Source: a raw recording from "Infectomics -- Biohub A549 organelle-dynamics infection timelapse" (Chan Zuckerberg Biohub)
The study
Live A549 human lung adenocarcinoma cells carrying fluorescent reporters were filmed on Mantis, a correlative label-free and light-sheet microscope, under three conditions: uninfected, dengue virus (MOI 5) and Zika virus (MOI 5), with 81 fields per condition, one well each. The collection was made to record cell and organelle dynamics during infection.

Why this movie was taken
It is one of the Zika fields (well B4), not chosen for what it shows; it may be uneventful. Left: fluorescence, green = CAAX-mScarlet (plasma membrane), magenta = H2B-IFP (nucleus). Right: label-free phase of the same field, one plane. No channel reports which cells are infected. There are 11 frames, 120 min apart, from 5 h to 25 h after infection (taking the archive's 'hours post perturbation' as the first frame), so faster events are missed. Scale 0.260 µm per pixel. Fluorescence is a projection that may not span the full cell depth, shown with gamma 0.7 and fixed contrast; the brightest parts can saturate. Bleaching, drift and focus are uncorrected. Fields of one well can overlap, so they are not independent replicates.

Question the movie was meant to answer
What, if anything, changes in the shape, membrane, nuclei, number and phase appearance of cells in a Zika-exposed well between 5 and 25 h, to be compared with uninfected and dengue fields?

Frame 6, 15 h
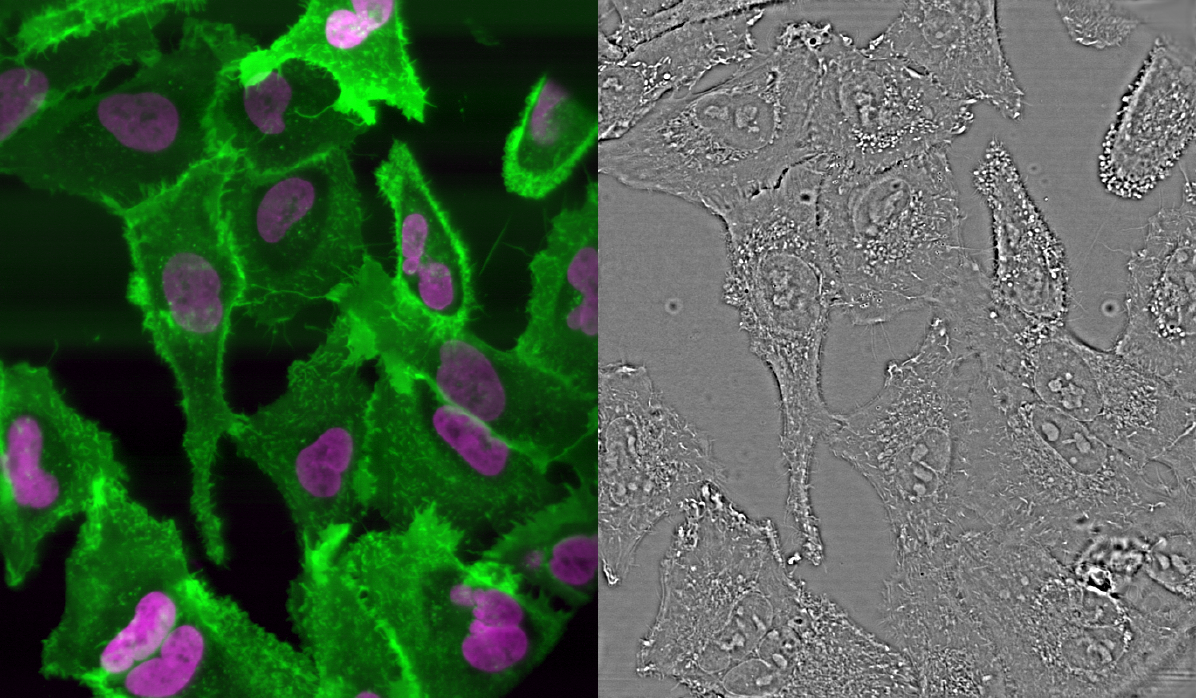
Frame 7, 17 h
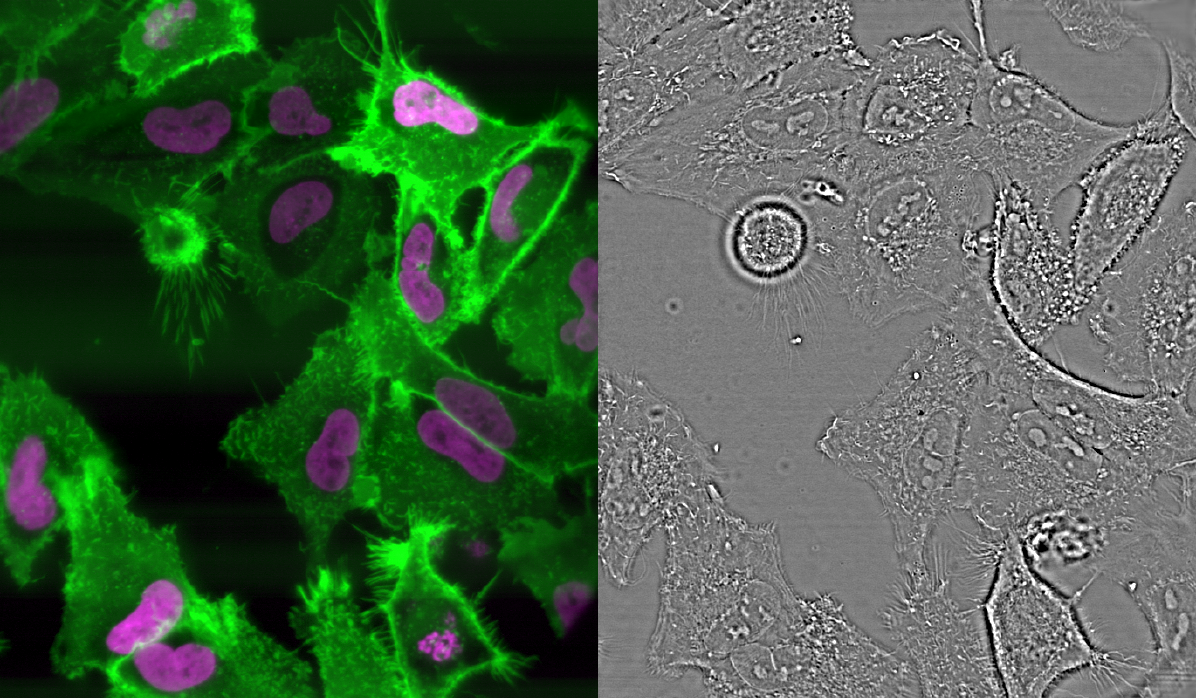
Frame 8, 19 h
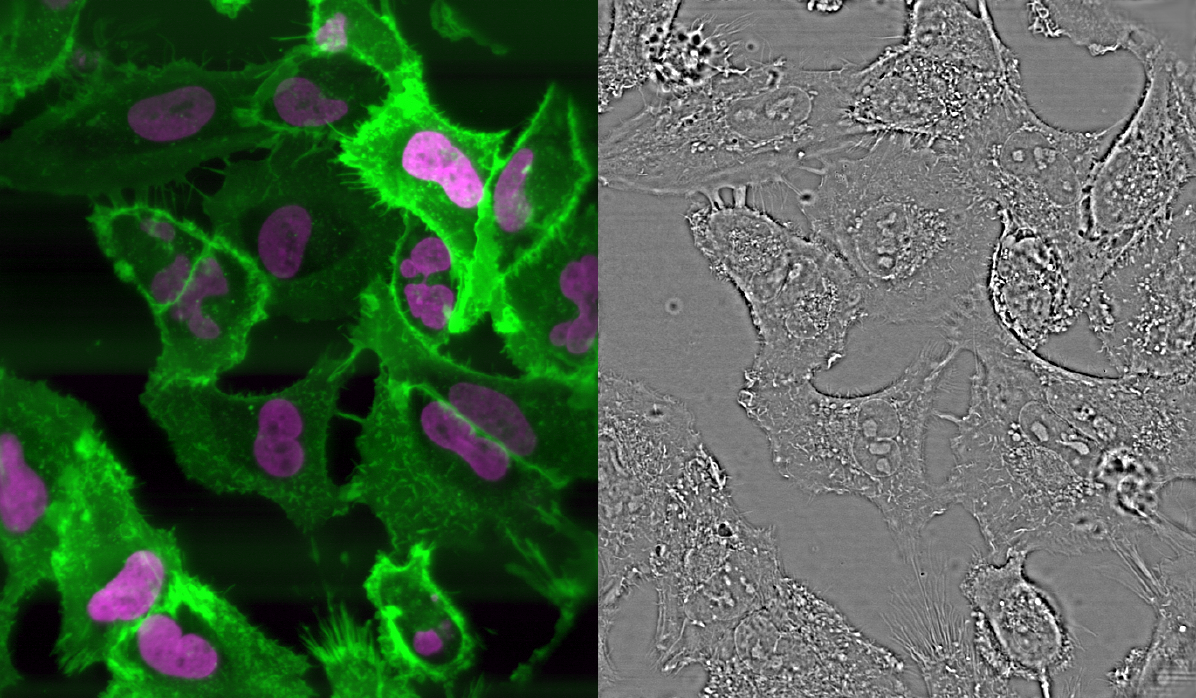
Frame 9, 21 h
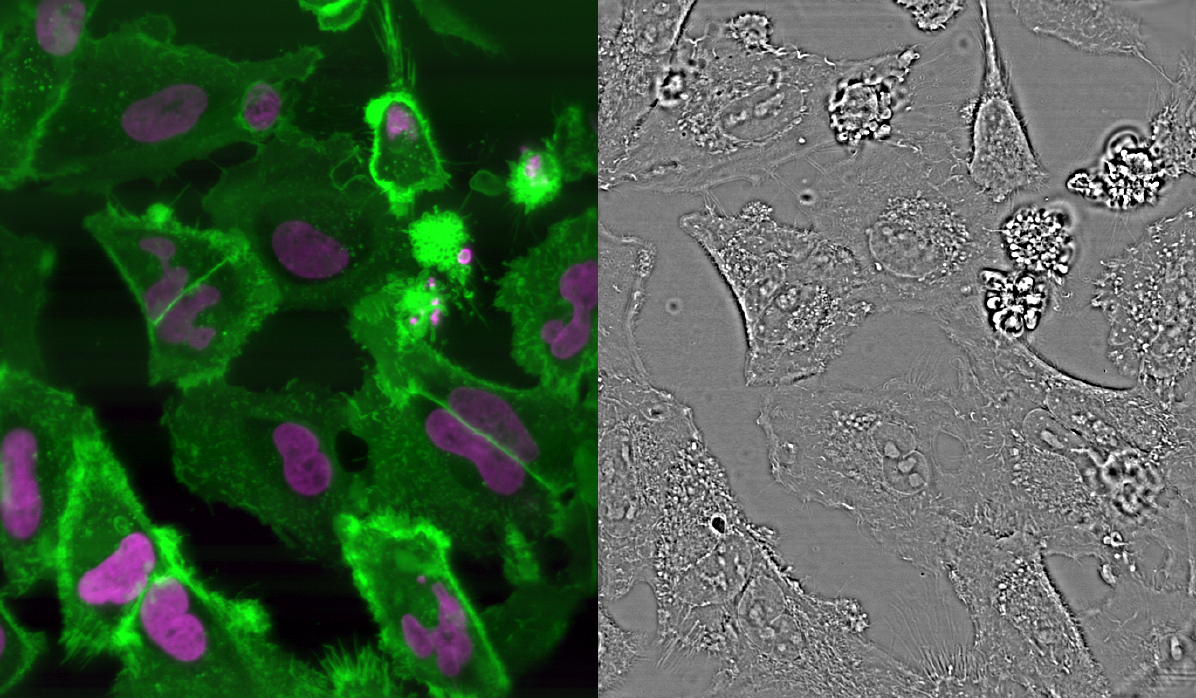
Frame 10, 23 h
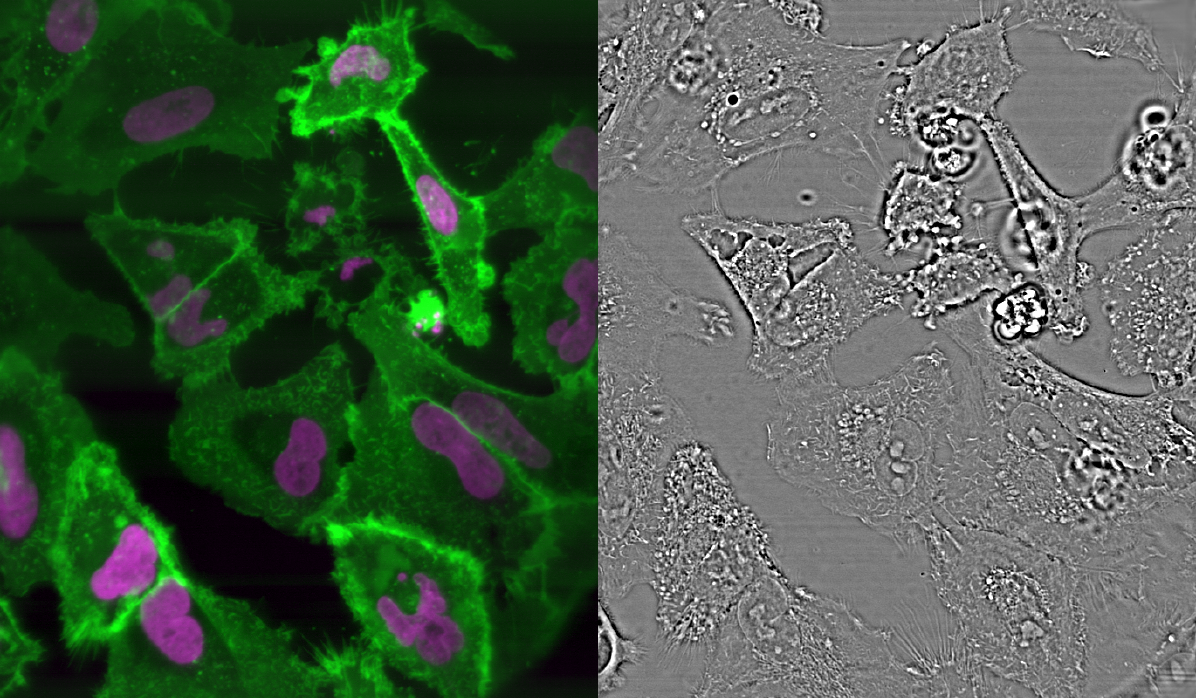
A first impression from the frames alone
Cells that had just come into contact collapse within one 2 h interval. Frames: the bright upper cell advances to touch the paired-nucleus cell and the oval cell rejoins both by 17 h. At 19 h a thick CAAX-rich arm of the bright cell runs down between them. At 21 h three blebbing bodies with beaded or clumped H2B occupy this area, while most cells around them stay spread. Knowledge: blebbing with broken chromatin fits apoptosis. Inference: such close clustering is hard to explain by independent random deaths. A shared trigger is possible, such as local viral spread, common lineage, a signal from the first dying cell, or damage passed by contact. Light damage alone would be expected to be less local. One event in one field cannot choose between these.

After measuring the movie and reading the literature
Three neighbouring cells die together; contact not shown
In one of six fields examined, three touching Zika-exposed cells broke up into blebbing fragments by 21 h, but four of their five nearest other neighbours lived, one of them apparently dividing, so nothing shows that touching caused the deaths.

What cannot be tested comes first. There is no caspase, viral or lineage marker, frames are 2 h apart, and clustering across all 243 fields could not be measured. The cause of these deaths is therefore untested.

The event is real: 3 cells in 1 of 6 fields. At 17 and 19 h a bright cell, an oval cell and a paired-nucleus cell touch, with intact nuclei. At 21 h all are gone and three blebbing bodies with beaded, ring-like or clumped H2B lie there, in fluorescence and in label-free phase. The fluorescence projection cannot have produced them, but may hide depth: 88% of the trio's H2B signal is missing at 21 h, so tracing the upper body to the bright cell is inference.

The trio is tight: the most compact of 364 triples, or second of 560 when touching nuclei are split, and first of 56 among CAAX-bright cells. With a minimal correction for six fields p is about 0.02, and the event was picked by eye because it looked clustered.

The title's hint that new contact mattered fares badly. The oval and paired-nucleus cells had touched at 5, 9, 11 and 13 h; only the bright cell was new. The paired-nucleus cell already looked sick at 19 h, so the collapse may not fit one interval. Of five other nuclei within 50 µm, one cell was blebbing at 21 h and apparently died; four appear to live. One of these, the central cell, shows two condensed chromatin masses at 23 h and two spread cells at 25 h, most likely a division beside the corpses. Closeness is not sufficient.

None of five other movies repeats the trio. Two Zika fields show isolated bodies; the dengue field shows two at 21 h, about 91 µm apart; two uninfected fields show no comparable bodies. With one well per condition this only hints at infection-linked death.

I favour apoptosis-like death among predisposed neighbours, at about even odds, then coincidence with selection, then a signal from the first dying cell. Against my own reading, the bright cell came from elsewhere, looked healthy at 19 h, and has no visible kinship. Published Zika damage in A549 begins near 24 h; contact-borne infection 2-6 h before death is too quick. The nearest opened parallel is correlated death of related cells under cisplatin, without an effect of proximity. The record reports nothing on this. What remains is one more instance of clustered death, without a mechanism.

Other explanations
1. Signal from the first dying cell (perhaps the paired-nucleus cell): about 15%. For: tight trio, that cell looks sick first, a fourth follows. Against: 4 of 5 nearby neighbours live, one apparently dividing; earlier oval-paired contacts passed without death; order within 2 h unseen; 0 of 5 repeats. 
2. Coincidence plus selection in a field where deaths occur: about 25%. For: one event picked afterwards, other debris from 13-19 h, p only about 0.02 after a minimal correction. Against: rank 1-2 among possible triples. 
3. Viral spread or damage through the new contact: about 3%. Against: only 2-6 h between bright-cell contact and death, while published onset of cytopathic change in A549 is about 24 h; MOI 5 exposes most cells at the start (inference). 
4. Light or reporter load: about 5%. For: ranks 1, 5, 6 of 14 in H2B and 1, 3, 4 in CAAX. Against: nuclei ranked 2-4 survive; uninfected fields imaged alike show no such bodies. 
5. Drift of bodies, projection or splice artefact: about 2%. The label-free single plane shows the same bodies, and shift between 19 and 21 h is under 1 px (fixed background may bias this, but neighbouring nuclei also stay put). Projection could hide H2B and overlap bodies at different depths, so it affects identity and exact spacing, not the deaths.

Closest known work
Nearest opened, for the explanation: PMC6299096 (passages): sister and cousin cells die at correlated times under cisplatin, unrelated cells equally close do not; different cells and trigger. Nearest opened, for the system: PMC9431523 (passages): Zika in A549, impedance falls from about 24 hpi with rounding, detached by about 60 hpi; bulk, no spatial timing. PMC7349056 (passages): Zika in A549, shrinkage and blebbing mainly in RIG-I knock-outs, MOI 0.1, day 4, wild type little affected. PMC7150866 (passages): soluble interferon-beta bystander apoptosis, La Crosse virus, keratinocytes. Not opened, abstracts only: PMC3779319 (apoptosis-induced apoptosis via TNF, fly), PMC11472926 (clustered apoptosis, fly epidermis), PMC11639682 (ferroptotic waves). Left as new: only one instance of a local trio of deaths in a Zika-exposed A549 well, with spared neighbours; no new mechanism.

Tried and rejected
H2B conservation to match bodies to cells: failed (88% of signal missing). Automated phase death count: fires on mitoses, not used for rates. The two condensed nuclei at 23 h as deaths: rejected, most likely a division. Reporter brightness as the whole explanation: clustering remains within the bright half and other bright cells live. Phase correlation gave implausible shifts at 15-17 and 23-25 h, against nuclear positions; not used for those. Baseline: triples this tight are 0.1-0.4% of all triples in the other five fields too, so crowding does not explain it. Pyroptosis or ferroptosis not favoured on morphology, but not tested.

